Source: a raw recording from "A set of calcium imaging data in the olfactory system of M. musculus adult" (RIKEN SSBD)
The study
In vivo two-photon GCaMP imaging of the adult mouse olfactory system (sensory neurons, their axon terminals, mitral/tufted cells), comparing activity during nasal airflow and during odors at several dilutions.

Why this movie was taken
It is one trial of a concentration series that also includes valeraldehyde mixtures and blanks; it was not chosen for what it shows and may be uneventful. A tracheotomized mouse receives artificial sniffing, one cycle per 0.6 s (inferred). The signal is GCaMP3 in mitral/tufted cells, probably dendrites in glomeruli (inferred). Odor: a mixture containing benzaldehyde, 1:900 (from the file label; proportions unknown). Stimulus times are not recorded; onset at about 55 s is inferred from other trials, and odor end is unknown. Both panels show the same 509 x 24 µm strip, 0.66 µm per pixel. Top: fluorescence in gray. Bottom: dF/F against the 48-53 s mean, blurred by 4 µm: black no change, red +30%, yellow +80%, white +150% or more, blue -25%, cyan -50%. There are 207 frames, 0.106 s apart, each the mean of 3 scans, covering 48.0-69.8 s of a 73 s recording. Motion and bleaching are uncorrected.

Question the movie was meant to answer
Does mitral/tufted cell fluorescence change during this odor trial, and if so where, when and in which direction?

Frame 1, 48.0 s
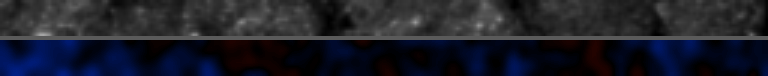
Mitral and tufted cells, the output neurons of the olfactory bulb, are at rest here with only artificial sniffing driving air through the nose. Each typically sends one apical dendrite into a single glomerulus, where sensory axons expressing one odorant receptor release glutamate onto it while periglomerular and short-axon cells shape the response through inhibition. The strip probably crosses several such glomeruli: GCaMP3 fills finely textured territories, roughly 60-120 µm wide, with bright puncta that may be dendritic branches cut in cross-section, separated by dark gaps where labelled dendrites are sparse.

GCaMP3 reports calcium entering through synaptic receptors and voltage-gated channels, so excitation should brighten a glomerulus, while inhibition can dim it only if resting calcium is high enough to fall. Because the tracheotomy uncouples nasal airflow from breathing, the 0.6 s sniff cycle sets when odor, and perhaps airflow's mechanical force, reaches the sensory neurons. The experiment asks which glomeruli the benzaldehyde-containing mixture excites or suppresses.

No glomerulus is strongly active now. Calcium signal sits near its resting mean, slightly below it in the glomerulus at one end of the strip and marginally above it in small patches elsewhere. A single frame cannot separate sniff-locked fluctuation from noise or slight tissue movement.

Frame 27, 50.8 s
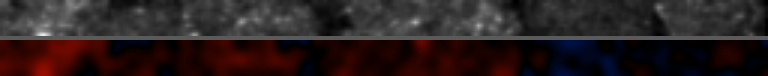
Before the expected odor onset, mitral and tufted cells are pulsed by every artificial sniff, with no sustained response. The glomerulus at the end with the brightest punctum rises to about +6 to +9% at 48.3, 49.0, 49.5, 50.1 and 50.8 s and falls to about -6 to -9% between, one cycle per 0.6 s. Airflow is the likely driver: in other mice, sensory neurons and bulb output neurons lock to sniffing without odor, at least partly through mechanosensation (PMC7378796).

The pulse is not uniform. The broad mid-strip territory swings about ±5% almost in time with the end glomerulus, the dendrites beside the end glomerulus and the far glomerulus peak about 0.1 s earlier, and the dim glomerulus moves roughly oppositely but by only 1-2%. Different sniff phases or local inhibition could produce these offsets. Lateral tissue movement is too small to explain them, at about 0.1 µm or less per cycle, although axial movement is not excluded. This sets the background any odor response must exceed.

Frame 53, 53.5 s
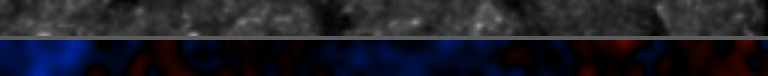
Mitral and tufted cells keep fluctuating around rest, with no sustained rise or fall, as expected before the inferred odor onset. The glomerulus with the brightest punctum dims by 51.7 s, is high again at 52.6 and 53.1 s, and falls below baseline at 53.5 s.

The timing strengthens the sniff-locking idea. The highs at 50.8 and 52.6 s lie three sniff periods apart, as do the deepest lows at 51.7 and 53.5 s, which fall half a cycle from those highs. Airflow may therefore be rhythmically exciting this glomerulus through mechanosensitive sensory axons, with calcium partly clearing between sniffs.

The broad mid-strip territory roughly follows, but the neighbouring dendrites dip at 52.6 s while the end glomerulus is high, so this is not a uniform brightness change. The dim glomerulus opposes it less consistently than before. Airflow-locked tissue movement remains possible: brightening along one glomerular edge at 52.6 and 53.1 s could be a slight shift.

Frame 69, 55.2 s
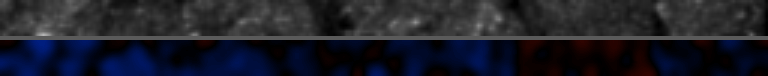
Most mitral and tufted dendrites keep pulsing at the sniff rate, still without a sustained odor response. The glomerulus with the brightest punctum is high at 53.7, 54.4 and 54.9 s and low at 53.5, 54.0, 54.6 and 55.2 s, one 0.6 s cycle between successive highs or lows. The broad mid-strip territory follows, and the rises near 54.3 and 54.9 s spread across most of the strip but reach no more than about +7%.

The dim glomerulus beyond does the reverse on nearly every half-cycle, by 1-3%, so its opposition is more consistent than I judged last time. It may be excited at a later sniff phase, or inhibited by periglomerular and short-axon circuits when its neighbours are active. GCaMP3 smooths fast calcium changes, so these small swings understate the underlying activity; some axial movement cannot be excluded, but the territories peak at different times and barely shift sideways.

At 54.7 s the territory before the dark gap is already slightly up while both neighbours are low, fitting its slightly earlier phase, and it has fallen by 55.2 s. At the inferred odor onset, then, no glomerulus has departed from its airflow rhythm.

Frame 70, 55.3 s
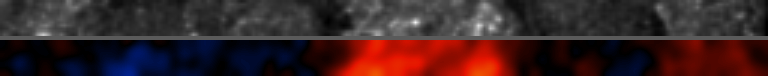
Mitral and tufted dendrites in the broad mid-strip territory now break from the airflow rhythm with a strong calcium rise, probably their first response to an odor-laden sniff. Within one 0.1 s frame they go from slightly below baseline to about +20 to +35%, averaging +27%, when no earlier swing there exceeded about +8%. The rise fills roughly 110 µm, strongest near both ends of the territory, and stops at the dark gap and at the border with the dim glomerulus. That fits glutamate from sensory axons carrying receptors tuned to a mixture component, opening synaptic and voltage-gated calcium channels throughout the tuft.

Tissue movement is an unlikely main cause, because the puncta brighten in place while dendrites before the gap stay at or below baseline. The glomerulus beyond the dim one also brightens, to about +11%, only slightly more than its earlier swings of up to +7% and at a phase when its airflow pulse is due, so odor is not yet certain there. The dim glomerulus merely returns to near baseline, and no new suppression is evident. Whether the mid-strip response lasts remains open.

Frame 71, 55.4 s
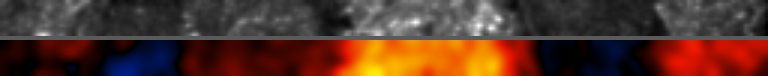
Odor excitation is still building in the mid-strip mitral and tufted dendrites and now probably includes a second glomerulus. Across the mid-strip territory calcium climbs from about +27% to +58% on average in one 0.1 s frame, highest again near the two ends. A rise this steep suggests sensory axons are still releasing glutamate within the same sniff, although GCaMP3's own rise time smooths and delays the underlying activity.

The glomerulus beyond the dim one doubles its change to about +24%, over three times its largest airflow swing, so I now favour an odor response there. Its smaller signal could reflect weaker receptor affinity for the mixture, or a later onset.

The dim glomerulus between them stays at or slightly below baseline, which argues against a strip-wide brightness change. Its slight dip matches its usual antiphase swing, so lateral inhibition is not shown. Dendrites before the dark gap rise to about +9%, already a little above any pre-odor swing there (+6%), so they may be starting to respond too. The dendrites beside the end glomerulus stay about 6% below baseline.

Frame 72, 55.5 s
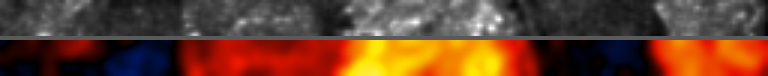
Odor excitation spreads to a third group of mitral and tufted dendrites. The territory before the dark gap climbs from about +9% to +23% across its width, ending sharply at its outer border. An airflow pulse is due at this moment, but earlier ones there never passed about +6%, so odor is the likely cause. Weaker or slower sensory input, or excitation spreading from neighbours, could explain the lag of about 0.2 s behind mid-strip.

The mid-strip dendrites gain calcium more slowly now, reaching about +69% on average, so influx may be approaching balance with clearance, or the indicator may be catching up. The second responder rises to about +45%, establishing it as odor-driven. The dim glomerulus between them stays near baseline.

The dendrites beside the end glomerulus miss a pulse. Airflow raised them by about 3-6% at this phase of earlier sniffs; now they sit about 4-5% below baseline, while the blank trial keeps pulsing. This is the first sign that odor removes activity as well as adding it, through interneuron inhibition, reduced sensory input or receptor antagonism.

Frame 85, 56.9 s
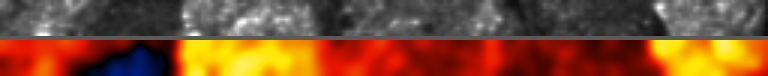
The odor response is confirmed in three glomeruli, each with its own time course. Mitral and tufted dendrites before the dark gap jump to about +93% by 56.0 s, peak near +118% at 56.6 s and drop to +78% at 56.9 s, probably a trough between sniffs. This group trails mid-strip by a few hundred milliseconds. The far glomerulus reaches about +72% by 55.7 s, peaks near +93% at 56.3 s and eases back to +72%.

Mid-strip dendrites, the first to respond, peak near +87% at 56.0 s and fall in steps to about +23% by 56.9 s while both other responders stay high. That rules out general odor loss or bleaching; receptor adaptation, presynaptic inhibition of sensory axons or periglomerular inhibition of the tufts could explain it, and the movie cannot separate them.

The end glomerulus is excited late, with pulses of about +22% at 56.4 s and +27% at 56.9 s, two to three times its airflow swings. The dendrites beside it stay near or slightly below baseline and have largely lost their sniff pulses, which the blank trial keeps, so they are probably suppressed. The dim glomerulus rises weakly, by about 7-14%.

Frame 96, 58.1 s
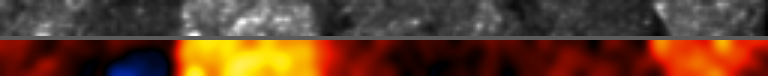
Each sniff is now renewing odor excitation in the mitral and tufted dendrites before the dark gap. Their calcium reaches about +107-112% at 57.2 and 57.8 s and dips to about +65-80% at 56.9, 57.5 and 58.2 s, one 0.6 s cycle apart. The pulse is about ±20%, eight times its pre-odor size although brightness has only about doubled, so sensory axons probably release glutamate on each inhalation; airflow-locked movement alone would not scale this way.

Mid-strip dendrites show smaller pulses, at 57.1 and 57.7 s, on a fading response that nears baseline by 58.1 s. The far glomerulus declines almost smoothly, from about +70% to +40%, so adaptation or inhibition differs between glomeruli.

The end glomerulus pulses to about +27% at 57.0 s and +25% at 57.5 s around a raised mean, then weakens. These peaks come about 0.2 s later in the sniff cycle than before odor, a shift absent from the blank trial. The blank drifts up by up to 9% at this stage, so part of the rise is not odor, but the later pulse supports a transient odor response. Dendrites beside it remain close to baseline with weak sniff pulses, consistent with suppression.

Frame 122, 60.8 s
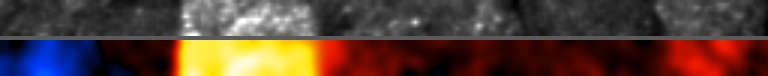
Mitral and tufted dendrites before the dark gap are still being driven by each sniff, with almost no net loss of response. Their calcium is near +105% at 58.4, 59.0, 59.7, 60.2 and 60.8 s and about +66-72% between, one pulse per 0.6 s cycle. Sensory input to this glomerulus probably adapts little. The far glomerulus keeps declining, from about +41% to +22%. Mid-strip dendrites keep only a small pulse, from baseline to about +15%, peaking nearly 0.2 s earlier in the sniff cycle than before odor.

The end glomerulus now sinks below rest. Its sniff-averaged calcium passes zero near 58.5-59 s and reaches about -10% by 60.8 s, about -20% around its bright punctum, and its pulses shrink while still arriving late. The blank trial stays about 5-9% above its baseline here and keeps its pulses, so this is probably suppression rather than drift or bleaching. Interneuron inhibition could cause it, but so could less sensory drive: in other mice, suppressed calcium in these cells nearly always came with reduced glutamate input (PMC8059884). The dendrites beside it sit at baseline with weak pulses, still short of their airflow rhythm.

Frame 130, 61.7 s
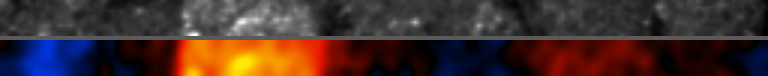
Sniff-driven excitation continues in the mitral and tufted dendrites before the dark gap but starts to fail, while the far glomerulus loses its response. The dendrites' calcium is about +106% at 60.8 s, +66% at 61.1 s, recovers only to +91% at 61.4 s and drops to about +58% at 61.7 s, so the last pulse is smaller and the fall after it deeper.

The far glomerulus falls from about +22% to near baseline, mostly after 61.4 s. Two glomeruli that had adapted very differently now decline together, and responses in the valeraldehyde trials of this series also start falling at about 61.2-61.5 s. Falling odor is therefore the likeliest cause, with odor ending shortly before, although the delivery time is not recorded.

Mid-strip dendrites still pulse weakly, close in phase to the main responder and earlier in the sniff than before odor. Movement driven by a fixed airflow cycle would not shift its phase this way. The dim glomerulus, raised about 10% throughout, pulses up to +16-17% in their troughs.

The end glomerulus stays about 10-14% below rest, recovering only partly at 61.2 s, which favours sustained suppression. The dendrites beside it regain a clear sniff pulse at 61.5 s, about +10%.

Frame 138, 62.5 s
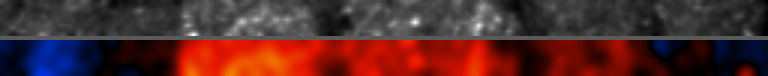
Odor drive to the mitral and tufted dendrites before the dark gap is now collapsing. The expected sniff pulse near 62.0 s barely registers, and calcium falls from about +58% to +30% by 62.3 s, its lowest since the response began. With the far glomerulus back around baseline, odor clearing is the simplest explanation, though adaptation or inhibition remains possible.

The dendrites beside the end glomerulus recover their sniff pulse at once, reaching about +16% at 62.1 s, larger than before odor. Release from odor-linked suppression would explain the return of the rhythm.

Mid-strip dendrites then re-activate. After a weak swing near 62.1 s they jump from near baseline to about +24% at 62.5 s, across the territory, with their puncta brightening in place. The rise comes roughly one sniff after that swing but far exceeds it, so it is more than airflow rhythm. Release from inhibition, recovery of blocked or adapted sensory axons, or an odor-off response could explain it; whether it lasts is unknown.

The end glomerulus remains suppressed, averaging about -11 to -17%, deeper near its bright punctum, and lifts slightly at 62.5 s. The dim glomerulus reaches about +19% at 62.3 s, its highest so far.

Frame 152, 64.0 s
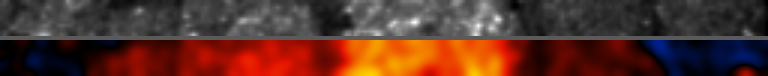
Mid-strip mitral and tufted dendrites have entered a sustained second excitation that climbs sniff by sniff. Their calcium peaks at about +41% at 62.6 s, +58% at 63.3 s and +63% at 63.9 s, one 0.6 s cycle apart, and falls only partly between pulses, to about +20-30%, as expected if each sniff adds calcium faster than it clears. The responder before the dark gap meanwhile declines from about +45% to +24%, so the rise is glomerulus-specific, not general brightening.

The end glomerulus regains its airflow swing, from about -15% at 62.9 s to +7% at 63.8 s, and the dendrites beside it pulse strongly, to about +17-20%. The return of both rhythms suggests release from suppression, probably as odor clears; the raised mean beside it is not special, because the blank trial reaches a similar level by now. Sensory axons recovering from adaptation or strong-odor block could re-excite mid-strip, and so could lifted inhibition.

The far glomerulus now sits a few percent below rest, perhaps an after-inhibition, though bleaching or drift could produce so small a drop. The dim glomerulus still pulses between about +4 and +19%.

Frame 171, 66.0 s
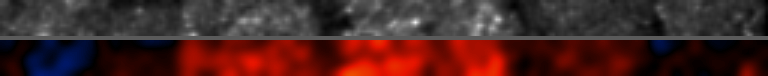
Mid-strip mitral and tufted dendrites hold their second excitation but have stopped building it up. Calcium peaks at about +60, +58 and +54% at 64.5, 65.1 and 65.7 s, and the troughs stay near +30% until the last, about +24% at 66.0 s. Each sniff still recruits them, and the excitation may be starting to fade very slowly.

The dendrites before the dark gap ease from about +30% to a weak plateau near +20% with almost no sniff modulation, so their strong odor drive is largely gone. Their steadiness also shows that tissue movement adds little to a bright glomerulus, so the ±14% mid-strip pulses are mainly calcium.

The end glomerulus again alternates across baseline, from about -5% at 65.4 s to +11% at 65.7 s, close to its pre-odor amplitude, and the dendrites beside it pulse to about +16%. This supports release from suppression and argues against lasting focus drift. The far glomerulus swings about ±5% around baseline in the airflow rhythm, so the after-inhibition I suggested was at most brief. The dim glomerulus stays about 6-8% above rest.

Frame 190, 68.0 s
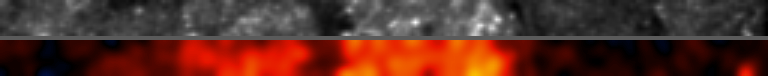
Mid-strip mitral and tufted dendrites sustain their second excitation, with one pulse per sniff and only a slow decline. Calcium peaks at about +53, +51, +50 and +47% at 66.3, 66.9, 67.5 and 68.1 s and falls to about +21-27% between. Sniffs still drive these dendrites about 13 s after the inferred odor onset, whether through residual odor or a circuit left excitable after inhibition.

The dendrites before the dark gap keep a plateau near +20%, edging toward +30% at 68.0 s, too little to call renewed drive.

The end glomerulus keeps a nearly full airflow swing, but its level slides from about +8/-6% to +2/-9%. The blank trial slides down by several percent over a similar period, so this need not be renewed or unfinished suppression. The far glomerulus swings about ±5% around baseline, which fits airflow rhythm rather than lasting inhibition. The dim glomerulus, still about 5-6% above rest, opposes mid-strip on most swings.

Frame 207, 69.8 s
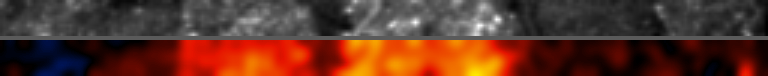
Mid-strip mitral and tufted dendrites remain sniff-driven as the movie ends, almost 15 s after the inferred odor onset. Their calcium peaks at about +47-53% at 68.7, 69.3 and 69.8 s and falls to about +22-28% between peaks, once per 0.6 s. Residual odor or lasting circuit excitability could sustain this. The pulses are mainly neural rather than movement, because the equally bright dendrites before the dark gap barely pulse and the blank trial's mid-strip swings only about ±2%.

The dendrites before the dark gap creep up to about +35-39%. I called their earlier rise too small for renewed drive; a slow, weak re-excitation now seems likelier, perhaps as inhibition lifts, though focus drift is possible.

The end glomerulus pulses from about -11% to +2%, with nearly its pre-odor amplitude. Its sniff drive has therefore returned, and its lowered mean resembles the late decline in the blank trial. The dim glomerulus still pulses out of step with mid-strip, to about +10-12%.

Overall, the trial shows odor excitation in three glomeruli, delayed re-excitation mid-strip, a brief excitation followed by probable suppression at the end, and a weak, slow rise in the dim glomerulus.

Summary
Mitral and tufted cells receive glutamate from odorant-receptor-specific sensory axons in glomeruli, where local interneurons shape their output; GCaMP3 reports the resulting calcium. Until 55.2 s, their presumed glomerular dendrites pulsed at every 0.6 s sniff, by less than ±10%. At 55.3 s the mid-strip glomerulus rose abruptly, peaked near +87% at 56.0 s and was almost back to baseline by 58.1 s. The far glomerulus peaked near +93% at 56.3 s and declined to baseline by about 61.7 s. Dendrites before the dark gap followed mid-strip by about 0.2 s, exceeded +100% by 56.1 s, pulsed with each sniff until about 61.4 s, then fell to about +20% by 66 s. From 62.5 s mid-strip dendrites were excited again, reaching about +50-60% at sniff peaks until 69.8 s. The end glomerulus was briefly excited around 56.3-58 s, sank below rest from about 59 s, and regained its sniff rhythm from about 63 s. The dim glomerulus rose weakly. Adaptation, reduced sensory input, presynaptic inhibition and interneuron inhibition could each produce these differences.

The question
Yes, fluorescence changes; the movie answers where, when and in which direction clearly for the main increases, and with fair support for decreases. Frames at 55.3 and 58.1 s show large increases confined to territories with sharp borders, far above the fluctuations at 48.0-55.2 s. The three large responses and the mid-strip second rise are absent from the blank trial, where no territory's average passes about +20%. The end glomerulus averages about -10 to -17% at 60.8-62.9 s, while the blank stays above its baseline, so suppression is probable. The dendrites beside it lose most of their sniff pulse from 55.3 to about 61.3 s, which the blank does not. The dim glomerulus rises about 8-13% from 56 s, against about ±3% in the blank. Responses decline together at about 61.4 s here and in the valeraldehyde trials, so odor probably ends just before then and the mid-strip second rise follows it; delivery times are not recorded, and this is one trial.

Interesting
1. Mid-strip dendrites respond first, fade while another glomerulus is still strongly driven, then re-activate about 1 s after the shared decline. In the valeraldehyde trials the same territory stays excited through odor at 1:8100 but collapses below baseline, without sniff pulses, at 1:300 and 1:100. That dose dependence favours strong-odor block or adaptation of sensory axons, though feedback inhibition would also grow with dose; elsewhere, glutamate drive onto these cells adapts more at higher concentration (PMC8059884). I am confident of the sequence, not the cause. Record odor with a photoionization detector, image sensory axon terminals or glutamate, and block GABA receptors locally.

2. Odor changes sniff timing as well as amount. During odor the end glomerulus pulses about 0.2 s later than before, and mid-strip about 0.2 s earlier; both move back afterwards, and neither shifts in the blank. Tissue movement locked to a fixed airflow cycle does not predict this. Odor-driven input at a new phase, or inhibition trimming part of the airflow response, could. Confidence in the shift is high, in its cause low. Vary dilution and sniff rate, and image sensory axons in the same glomeruli.

3. The end glomerulus drops below rest after a brief excitation. Lateral inhibition may remove airflow-driven calcium, but in other mice such suppression usually accompanied reduced glutamate input (PMC8059884), and odorants in mixtures can antagonize receptors (PMC7335155). Confidence in suppression is moderate. Image glutamate and calcium together, present the components singly, and block inhibition; a calcium-insensitive red marker would settle axial movement.

